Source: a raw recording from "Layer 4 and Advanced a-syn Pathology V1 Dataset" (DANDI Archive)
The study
Alpha-synuclein preformed fibrils, which seed Lewy-like aggregates, were injected into mouse primary visual cortex (V1), and neuronal calcium was imaged there in vivo months later. This mouse belongs to the advanced-stage Thy1-jRGECO1a group. The file does not say whether it received fibrils or was a control.

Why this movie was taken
It is one of many runs collected to follow cortical activity, not chosen for its content. This is a spontaneous run, 11 months after injection. Two-photon imaging of jRGECO1a, a red calcium indicator in excitatory neurons, shown in grey; it brightens when they fire and does not label aggregates. Left: fluorescence at fixed contrast. Right: same field, dF/F against each pixel's 30th percentile in this clip, black 0% to white +42%; fine speckle is noise, embossed edges are tissue motion. Raw rate 10 Hz, 4 frames averaged, so 0.4 s per movie frame; 150 frames, 0 to 59.6 s, from late in the run (raw frames 2396-2995 of 3000). Rigidly aligned (largest shift 2 px), smoothed in space and time, so single spikes and fast timing are not resolved. Bleaching not corrected. Scale not recorded; orientation may be rotated or mirrored.

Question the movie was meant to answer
What spontaneous calcium activity, if any, occurs in this field, where and when?

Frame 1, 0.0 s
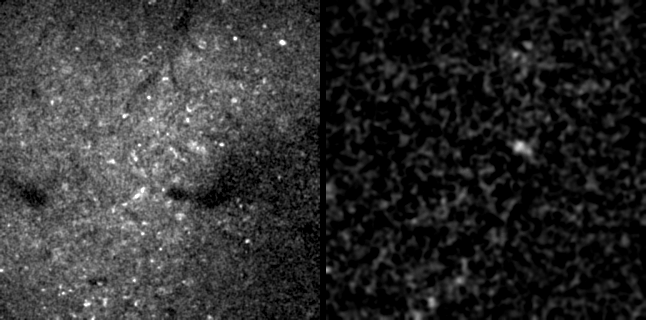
The field is a patch of mouse primary visual cortex, where excitatory neurons form recurrent networks that keep firing without a stimulus, driven by one another, by thalamic input and by the animal's arousal state. Each spike opens voltage-gated calcium channels, and jRGECO1a binds the incoming calcium and brightens; pumps and exchangers then clear it over hundreds of milliseconds, so bursts of spikes sum into the slow transients resolvable here. In other work, alpha-synuclein aggregates disturb synapses and neuronal excitability, but this mouse's treatment is unstated, so its activity cannot be assigned to pathology.

At this moment most of the network is quiet or firing below detection. One compact site beside the large dark region is clearly raised in dF/F and coincides with a bright patch in the fluorescence, so it is probably a neuron's cell body already in a transient whose onset we missed. Weaker spots toward two opposite edges of the field may be further active cells or processes. The dark branching bands are probably blood vessels or their shadows. Many sharp bright puncta show no matching dF/F rise; they are probably lysosomal indicator deposits, which jRGECO1a is known to form, or age-related lipofuscin, rather than firing cells.

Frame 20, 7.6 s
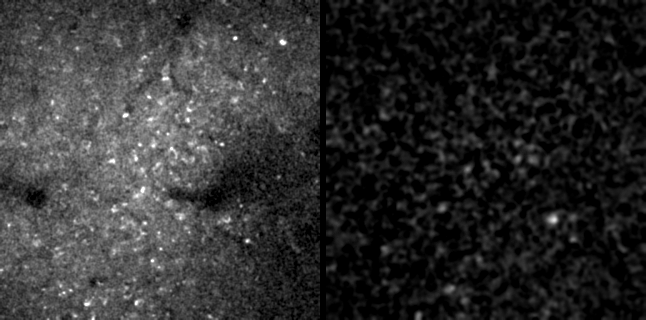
The network stays sparsely active: individual sites rise and fall at different times, and no wave or field-wide burst appears. The site beside the large dark region was already weaker by 1.2 s and lost in the background by 2.4 s, as expected when firing stops and the cell clears its calcium, so it was a transient rather than a fixed bright deposit.

At 2.4 s several separate sites in the half of the field below the dark region were raised together, and most had faded by 4.0 s. Shared input could have recruited them, but one brief coincidence cannot show that. A neuron just below the dark region then gives the strongest transient of this stretch: it climbs from 2.8 s, peaks at 3.2 s with a matching soma-sized patch in the fluorescence, and is gone by 4.0 s. A central site near the elongated bright structure, briefly raised at 1.6 s, fires again more strongly at 5.6-6.0 s, so at least one cell repeats within seconds. At 7.6 s a different site, just beyond the dark region, is the strongest, probably another neuron beginning a short burst.

Fainter spots among the central puncta change from frame to frame and may be noise. The bright puncta keep their contrast throughout, so the focal plane is steady here.

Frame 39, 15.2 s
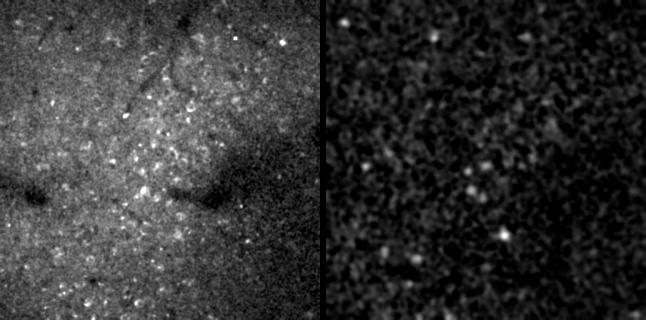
A neuron below the dark region produces the clearest transient so far. It is faintly raised at 12.8 s, very bright at 13.2-14.0 s and weaker but still bright at 15.2 s, with a matching soma-sized patch in the fluorescence. Since calcium clears over hundreds of milliseconds, a signal held for more than two seconds means the cell probably fired a train of spikes or repeated bursts rather than one spike. The site beyond the dark region had largely faded by 8.8 s, again pointing to a brief burst.

Activity otherwise moves between small groups. Two adjacent central sites rise at 10.0 s, and a neighbour near the dark region's tip is strongest at 10.8 s. A neuron near the lower edge then takes over, strong from 11.6 s, peaking at 12.0 s and fading by 12.8 s with a weaker neighbour. At 15.2 s several central spots are up, with scattered sites toward the edges, while diffuse dF/F also lifts slightly. Shared recurrent or arousal-linked input could recruit them together and raise neuropil calcium at the same time. The bright puncta keep their contrast, so a focus shift is unlikely to explain this group.

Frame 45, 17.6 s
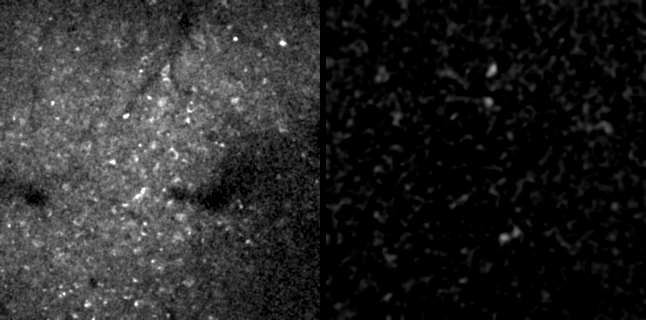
The neuron below the dark region probably fires a second burst. Its first transient fades through 15.6 s and is lost in the background by 16.0 s. The same site then rises faintly at 16.4 s, is strong at 16.8-17.2 s and weakens at 17.6 s. Calcium therefore had time to clear between episodes, which points to separate bouts of firing rather than one sustained train. A fainter spot beside it, clearest at 17.2 s, could be a neighbour or one of its own processes.

Other sites take turns. One central site, already active at 5.6 s, peaks near 16.0 s; another just below it peaks at 16.4-16.8 s, and a pair nearer the field edge peaks at 16.8 s. Staggered peaks fit sparse recurrent firing better than one common volley, though too few cells are involved to infer a sequence.

By 17.6 s the diffuse signal of the field drops by a few percent, most in its lower and central parts, while bright puncta keep their contrast. Weaker activity in the neuropil, the mesh of fine axons and dendrites, is therefore a likelier reason for the darker dF/F than a change of focus.

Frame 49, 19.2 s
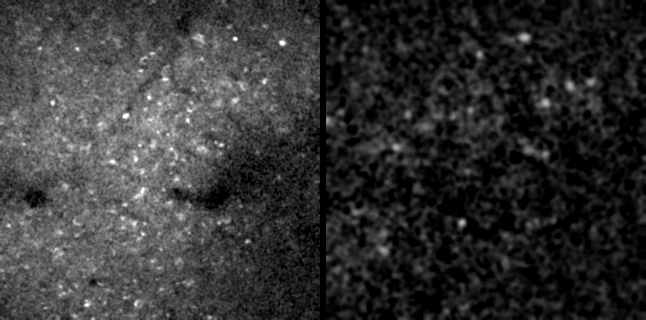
New firing is hard to establish here, because the tissue shifts through the focal plane just as new sites appear. At 18.0 s, before that shift, diffuse fluorescence is about 4% below its usual level and the neuron below the dark region is no longer distinct, so this brief quiet is probably real, with its second burst over.

At 18.4-18.8 s the fixed bright puncta lose about a fifth of their contrast. Two sites rise in step with this, one left of the dark region's tip and below the bright elongated structure, the other farther toward the left edge; both peak at 18.8 s and are weaker by 19.2 s. They could be two neurons firing under common drive, but structures carried briefly into focus are at least as likely. In other work, movement of the animal displaces V1 axially by several micrometres and changes the brightness of small structures (PMC7318612); behaviour is not reported here.

By 19.2 s a looser group beyond the dark region is brighter and dF/F lifts diffusely across much of the field. The lift grows while the puncta partly recover, so it may include neuropil calcium from widespread weak input, as arousal can produce in mouse V1, though displacement still contributes.

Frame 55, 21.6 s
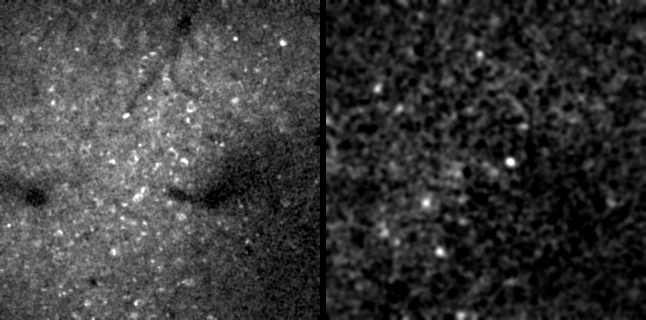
A neuron or process beside the upper vessel branch probably fires a longer burst. It is faint at 19.6 s, strong from 20.0 s, brightest around 20.4-20.8 s and weak again by 21.6 s, with matching brightening in the fluorescence. The same site was raised around 5.6 s in a steady plane, so it can report firing, but the tissue is displaced now and its size and duration here are less certain. If firing, a signal held up for more than a second suggests repeated spikes followed by clearance.

Meanwhile, sites at the lower and left edges peak near 20.0-20.4 s and fade. By 21.2 s activity appears elsewhere: one site just above the dark region and two in the lower left half of the field are bright, and all three persist at 21.6 s, so they are not single-frame noise. Different small groups taking turns still fits sparse recurrent firing.

The diffuse lift eases by 20.4 s and then returns, slightly exceeding its 19.6 s level by 21.6 s. Fixed puncta stay dimmer than usual throughout, most at 20.0-20.4 s, so displacement has probably contributed to this apparent handover, although it cannot by itself account for a diffuse rise across so much tissue.

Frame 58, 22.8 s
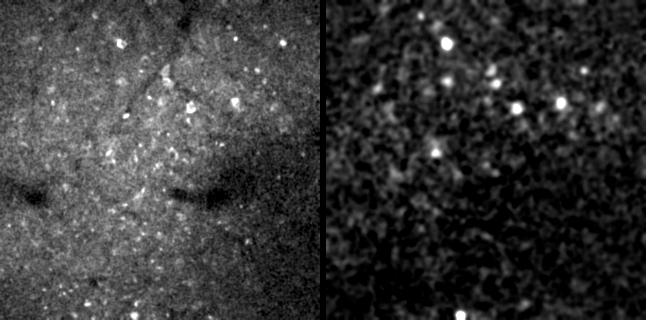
At least six neurons or processes, spread across the half of the field above the dark region, probably fire together, the broadest recruitment so far. Two sites left of the upper vessel are faintly up at 22.0 s. By 22.4 s these and others beside the vessel branch, near its right-hand side and farther down on the left are strong, and most hold or brighten at 22.8 s. Several have matching soma-sized patches in the fluorescence, some ring-like, as expected when indicator fills cytoplasm around a dark nucleus. Near-simultaneous onset suggests shared recurrent or arousal-linked input, with repeated spikes sustaining calcium. A site at the lower edge also strengthens.

The previous group, above the dark region and in the lower left, weakens by 22.0 s and is largely gone by 22.4 s. However, ring-like cells there dim and the dark region changes shape, so focus shift probably exaggerates this handover and may add some new sites. Several fixed bright puncta show no matching rise, arguing against uniform brightening.

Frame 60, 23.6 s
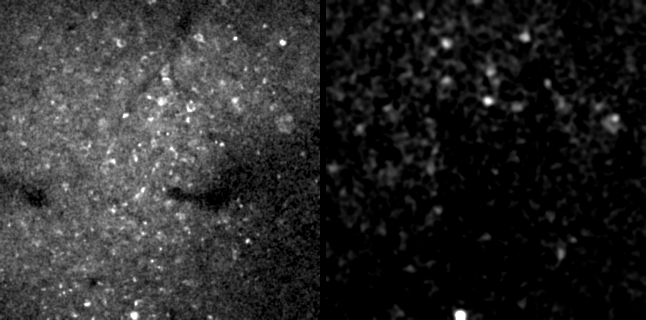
The broad recruitment is ending as its neurons probably stop firing and clear their calcium, though not in step. The site farthest down on the left and the one right of the vessel fork are already weaker at 23.2 s, whereas the site upper left of the vessel and the one farther right hold until then and drop by 23.6 s. A shared start with staggered decay suggests common input followed by bursts of different length.

A neuron just below the vessel fork joins late: it is faint at 22.8 s, clear at 23.2 s and strongest among the central sites at 23.6 s, with a matching soma-sized patch. A broad, cell-like patch near the right edge also strengthens, and the lower-edge site stays bright throughout, probably through continued firing.

The fixed bright puncta regain their full contrast by 23.2 s, so the focal plane has returned. Sites still bright then, including the late joiner and a ring-like cell beside the upper vessel that rises at 23.6 s, are therefore likely to be firing rather than carried into focus. Background dF/F keeps falling after the plane has settled, first in the lower half of the field, which points to declining neuropil activity.

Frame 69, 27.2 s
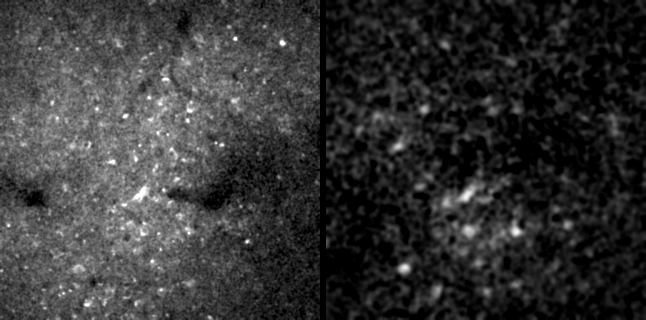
The network passes through a field-wide lull in its neuropil, the mesh of fine axons and dendrites whose summed calcium follows shared input, and then recovers. Mean fluorescence sinks by about 10% to a minimum near 25.0 s; tissue above dark level loses about 15% in the lower and central field, 9% in the upper field and only about 5% in the vessel shadows. Bright puncta keep their contrast, so neither refocusing nor dimmer illumination explains it. Reduced shared input is likely, as V1 neuropil fluctuates coherently over at least 200 micrometres in other work (PMC5519560), although a blood-volume change that absorbs light remains possible.

The late-joining neuron below the vessel fork weakens by 24.0 s and is lost by 24.8 s; the lower-edge neuron, strong at 24.0 s, is essentially gone by then, so its firing has probably stopped. Sparse firing may still persist, because a site near the left edge stands out from its darkened surroundings through 24.8-26.4 s and one left of the upper vessel joins by 26.0 s.

The upper field recovers first. As the lower field returns, at 27.2 s, two sites below the dark region, one farther down on the left and the elongated structure beside its tip brighten together, which probably marks renewed common input.

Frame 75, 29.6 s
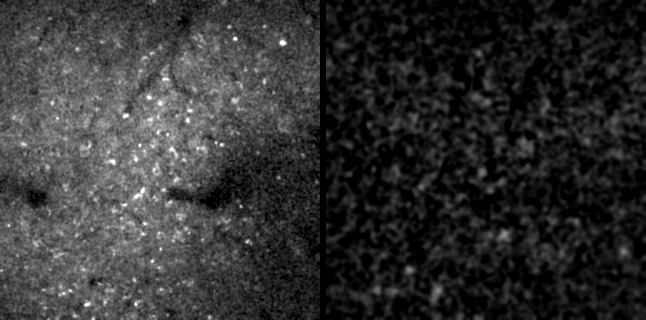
The recruited sites fall silent in sequence. The two neurons below the dark region hold through 27.6 s and largely fade by 28.0-28.4 s. The site farther down on the left stays strong through 28.0 s and is lost by 28.8 s. These staggered endings fit short bursts of different length, each followed by calcium clearance.

The elongated structure outlasts most of them, and its parts do not act as one. The end nearest the dark region peaks at 27.6 s and is fading by 28.4 s, when the rest is still bright; both are lost in dF/F by 28.8 s, leaving a thin streak in the fluorescence. A segment in line with it, farther from the dark region, peaks later still, at 28.0-28.4 s. Adjoining neurons or processes firing slightly apart could produce this, whereas calcium spreading along one dendrite with its spikes would be far faster. Bright puncta keep their contrast and position, so drift through focus is a weak explanation.

From 28.8 s only weak spots remain, including a faint patch where the neuron below the dark region fired earlier. Diffuse dF/F is still moderate, so compact bursts can end while neuropil activity continues.

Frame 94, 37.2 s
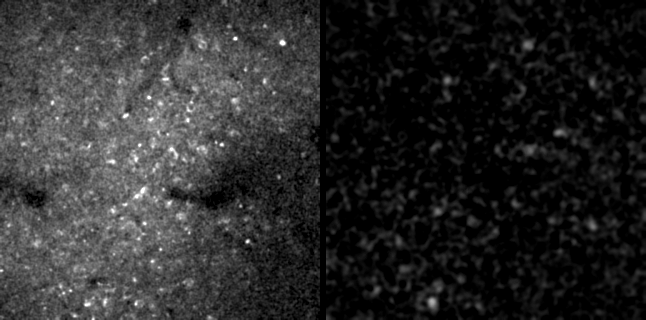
The network keeps up sparse firing, with different neurons taking short turns. At 30.8 s a ring-like cell beside the top of the upper vessel is strongly raised, with a matching bright ring in the fluorescence, and a second ring-like cell near the dark region is up more weakly. Both have dropped by 32.0 s, when several sites in the lower half and the elongated structure are weakly raised instead. That second group sits in a patchy background lift while bright puncta keep their contrast, so shared input adding neuropil calcium is likelier than a focus shift.

The neuron below the dark region that burst at 13-17 s is raised again at 32.0-32.8 s. The soma-sized site just above it, which fired at 3.2 s, peaks at 34.4-34.8 s and is nearly lost by 36.0 s. A central neuron above the dark region is faint at 34.8 s, strong at 36.0 s and gone by 37.2 s, as expected for a brief burst followed by clearance. At 36.0 s scattered sites near the lower edge and in the upper field are also bright while background dF/F is low, so uniform brightening cannot explain them.

By 37.2 s only a lower-edge site and weak spots remain, consistent with another lull in compact firing.

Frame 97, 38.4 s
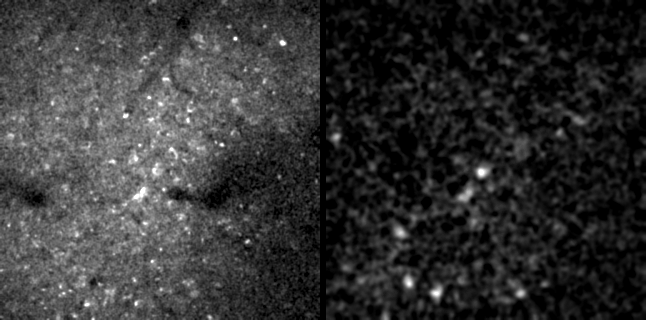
The lull ends as neurons in the lower half of the field resume firing, staggered at first and then more together. A site near the left edge is faint at 37.6 s and clear at 38.0 s. A central neuron just above the dark region's tip is undetectable at 37.6 s, distinct at 38.0 s and strongest at 38.4 s, with a matching soma-sized patch in the fluorescence. Its signal climbs over successive frames, so it is probably adding spikes faster than it clears calcium. The lower-edge site seen at 37.2 s fades, while a close neighbour strengthens through 38.4 s.

At 38.4 s at least three more sites rise abruptly: one farther down on the left and two near the lower edge. The elongated structure brightens with them, and background dF/F lifts at the same time. Fixed bright puncta keep their contrast while this happens, so the sites and the diffuse lift together point to shared input reaching cell bodies and neuropil rather than to drift through focus. The central neuron's earlier onset suggests it was not simply following that common drive.

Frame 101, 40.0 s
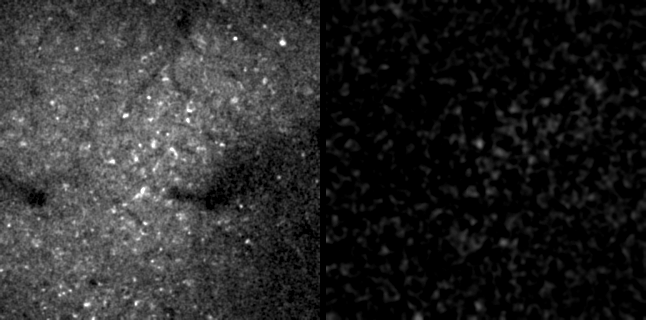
The recruited neurons stop firing and clear their calcium, and the network enters another lull. The central neuron holds through 38.8 s, is weaker at 39.2 s and nearly gone by 39.6 s. The site farther down on the left also fades at 39.2 s, while the right-hand neuron of the lower-edge pair stays bright longest, with a faint trace at 39.6 s. Slightly different end times fit bursts of different length.

The elongated structure follows a later course: it peaks at 38.8-39.2 s and drops abruptly by 39.6 s, leaving a thin streak in the fluorescence. Its peak trails the central neuron's by about 0.4-0.8 s, so it is probably one or more separate cells or processes that fired briefly rather than part of that neuron.

Diffuse dF/F falls at the same time, and by 40.0 s very few sites stand out even against their own surroundings. Bright puncta keep their contrast across the drop, so this is likely a real pause in both compact firing and neuropil activity, though firing below detection cannot be excluded.

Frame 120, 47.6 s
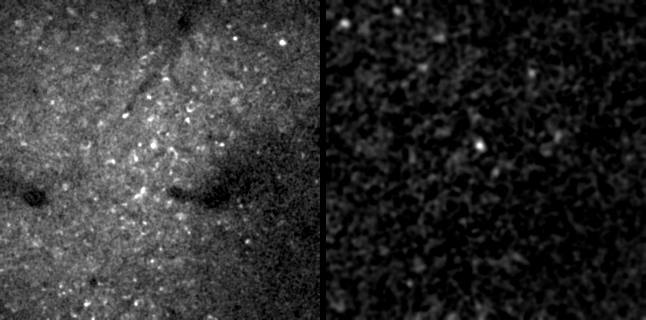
The lull gives way to sparse firing, first clustered and then handed among scattered neurons. At 40.8-41.2 s a central neuron and several close neighbours toward the dark region are raised together, then lost by 42.4 s, so local recurrent input may have recruited them briefly. The central site, faint at 40.0 s, is strongly raised again at 47.6 s while its former partners are not, which suggests the cell can also fire without that group.

Another neuron, between this site and the elongated structure, stays up without a break from about 43.2 to 45.2 s and is weak by 46.4 s, so it probably fired in one sustained train. This is the site that was briefly active at 5.6 and 16.0 s. Lower-edge sites join at 44.0 s with a diffuse lift, probably neuropil calcium, since bright puncta keep their contrast.

The elongated structure shows that it has two separable parts: only the end nearest the dark region brightens at 42.8 s, and only the part farther away at 46.4 s, the second time while background dF/F is low. Two adjoining neurons or processes therefore explain it better than one object drifting in focus. A site left of the upper vessel is up at 46.4 s too. By 47.6 s these have faded and separate sites near the upper edge are up instead.

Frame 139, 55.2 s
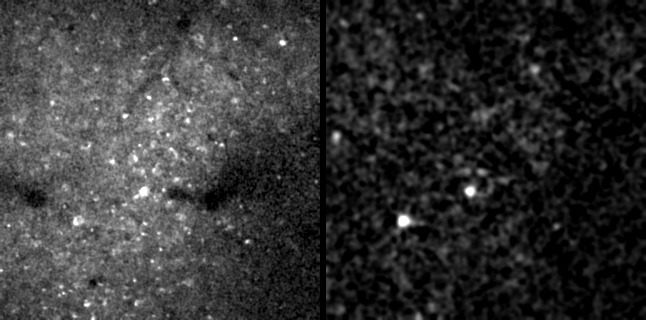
Small groups of neurons keep taking turns. The cell active at 47.6 s weakens, while its neighbour on the dark-region side becomes very bright at 48.4-49.2 s, falls near the background at 50.0 s, and returns from 50.4 s to a second peak at 51.2-52.0 s before fading by 52.8 s. Its ring-like soma brightens too, so this is probably two bursts with calcium largely cleared between them. A site left of the upper vessel, already up at 50.0 s, strengthens through 51.2 s. Lower-edge neurons are active at 50.0 s, and a different set below the dark region and toward the lower left at 52.8 s, before near-quiet at 54.0 s.

The end of the elongated structure nearest the dark region then fires: it is already bright at 54.4 s, compact and soma-like, so it probably is a neuron's cell body. A ring-like cell in the lower left follows, undetectable at 54.4 s, partly raised at 54.8 s and very bright at 55.2 s. The two overlap, perhaps under shared input, but their starts differ by about half a second. Bright puncta keep their contrast while both rise, so a focus shift is unlikely to have revealed them.

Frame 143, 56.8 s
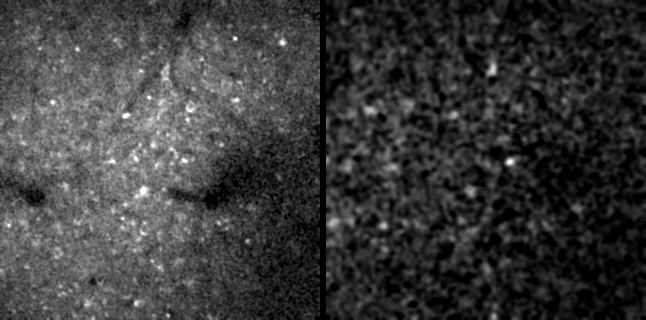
The two overlapping neurons stop firing at different times. The ring-like cell in the lower left holds through 55.6 s, is faint at 56.0 s and lost by 56.4 s, so its burst has probably ended and its calcium cleared. The compact, soma-like end of the elongated structure, which started first, stays bright through 56.4 s and is weak by 56.8 s. Some two seconds of raised signal far outlasts indicator decay, so repeated spikes probably sustained it.

The structure stays up while background dF/F is low and bright puncta keep their contrast, so a firing cell body is well supported for this episode. Its final drop is less certain, because the tissue leaves the focal plane as it happens.

A weaker site below it is up at 56.0-56.4 s, perhaps a neighbour's brief burst. By 56.8 s fixed puncta have lost about a fifth of their contrast. A compact site just above the dark region, a patch at the upper vessel fork and scattered sites on the left rise in the same frame, while diffuse dF/F lifts. Displacement may explain several of these, especially the patch at the fork.

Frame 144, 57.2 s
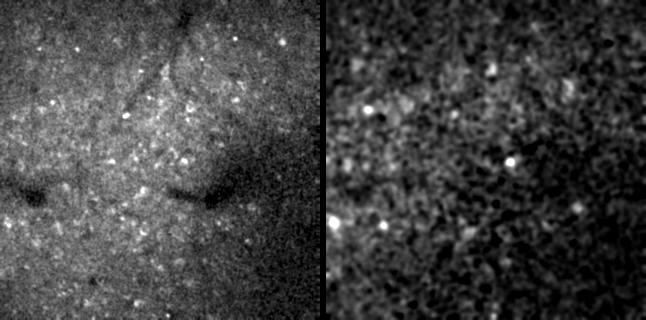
At least four neurons or processes scattered across the field brighten together, but the tissue is at its most displaced, so shared firing cannot be separated from a changed focal plane. The compact site just above the dark region, one left of the upper vessel, one at the left edge and its neighbour below the left dark patch were already faintly to moderately raised at 56.8 s, and all are markedly brighter by 57.2 s. The site above the dark region is the best candidate for real firing: it has a matching compact patch in the fluorescence and began to rise slightly before the displacement. If the others fire too, common recurrent or arousal-linked input could recruit them.

The elongated structure has now lost its dF/F signal, as a burst ending or a loss of focus would both produce, while the patch at the vessel fork merely holds. Fainter patches appear right of the upper vessel and beyond the dark region.

Background dF/F reaches its highest level of the clip so far, mainly in the left and upper field, while fixed puncta have lost about a fifth of their contrast. The left-edge site is especially doubtful, because it lies on or beside a bright punctum. Movement with arousal could produce both the displacement and a true neuropil rise.

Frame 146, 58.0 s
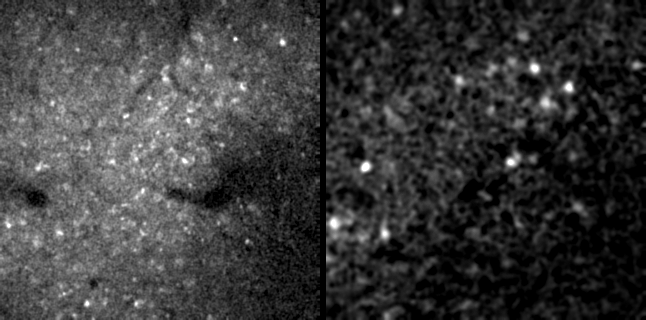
Firing probably passes to a partly new group of neurons or processes, including a cluster right of the upper vessel. One cluster member, already faint at 57.2 s, is strong by 57.6 s and stays bright, while two neighbours climb from weak at 57.6 s to clear at 58.0 s. A site just above the left dark patch also rises by 57.6 s and holds, with a matching bright patch in the fluorescence. These gains persist as background dF/F falls, so uniform brightening cannot explain them; local shared input could.

The earlier group declines unevenly. The site left of the vessel weakens at 57.6 s and is nearly lost by 58.0 s, whereas those above the dark region and at the left edge hold before easing, as expected for bursts of different length.

The left-edge site's neighbour stretches and then shifts downward, so the earlier firing reading is weakened there: an oblique process crossing focus is likelier. The vessel shadows and ring-like cells also change, so focus shift may exaggerate the wider handover.

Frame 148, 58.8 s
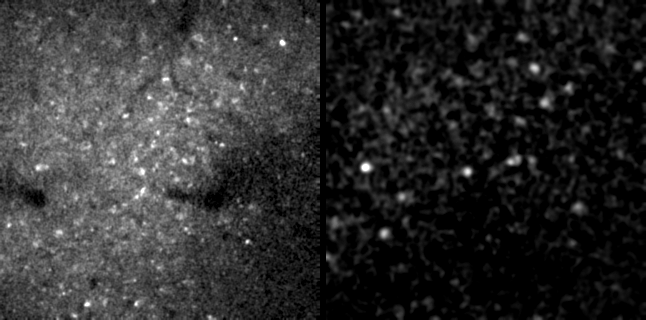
Several of the active neurons or processes are clearing their calcium, while others keep firing and another probably starts. The left-edge site declines fastest, already weaker at 58.4 s and nearly lost by 58.8 s. The cluster right of the upper vessel fades out of step: its right-hand member drops by 58.4 s, while the other two are still visible at 58.8 s. The site above the dark region also eases, as expected when bursts end at different times.

The site just above the left dark patch stays strong throughout, now for over a second and against a falling background, so repeated spikes probably sustain it. A site just above the elongated structure is faint at 58.4 s and clear at 58.8 s, with a matching bright spot in the fluorescence. The same site fired around 5.6, 16.0 and 44 s in a steady plane, so a new burst is likelier here than a focus effect. Fixed puncta are regaining contrast but remain dimmer than usual, so displacement may still shape the wider decline.

Below the left dark patch, the earlier upper spot has gone and a compact spot slightly lower holds its place and nearly its brightness. It is probably a separate cell or process firing, not one decaying transient.

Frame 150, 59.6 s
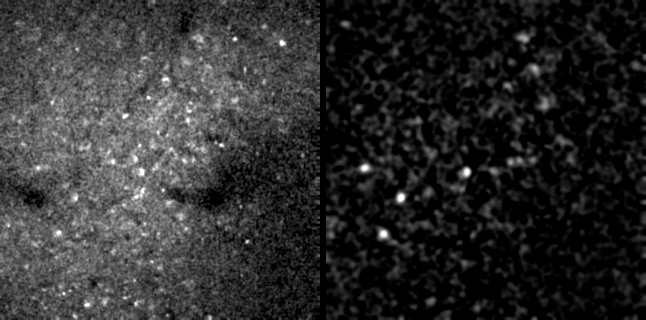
The network ends the clip still firing sparsely, with activity now concentrated in the lower left. A neuron or process just right of the left dark patch, faint at 58.4 s, is clear by 59.2 s and strongest at 59.6 s, with a matching bright spot in the fluorescence, so it is probably adding spikes faster than it clears calcium. The compact spot farther below, steady at 58.0-58.8 s, also strengthens over the same frames, which supports its being an active cell or process. The site just above the elongated structure strengthens by 59.2 s and holds, supporting a new burst there.

The long-active site above the left dark patch holds with little change, so its firing probably continues. The cluster right of the upper vessel and the site above the dark region are weaker by 59.6 s, consistent with calcium clearance. Fixed puncta have regained most but not all of their contrast, so some displacement persists, but it cannot readily explain the stepwise rises already under way at 59.2 s. The grainier look of the last frame reflects less averaging at the clip's end rather than blurred tissue. The clip ends before these new transients decay, so their duration stays unknown.

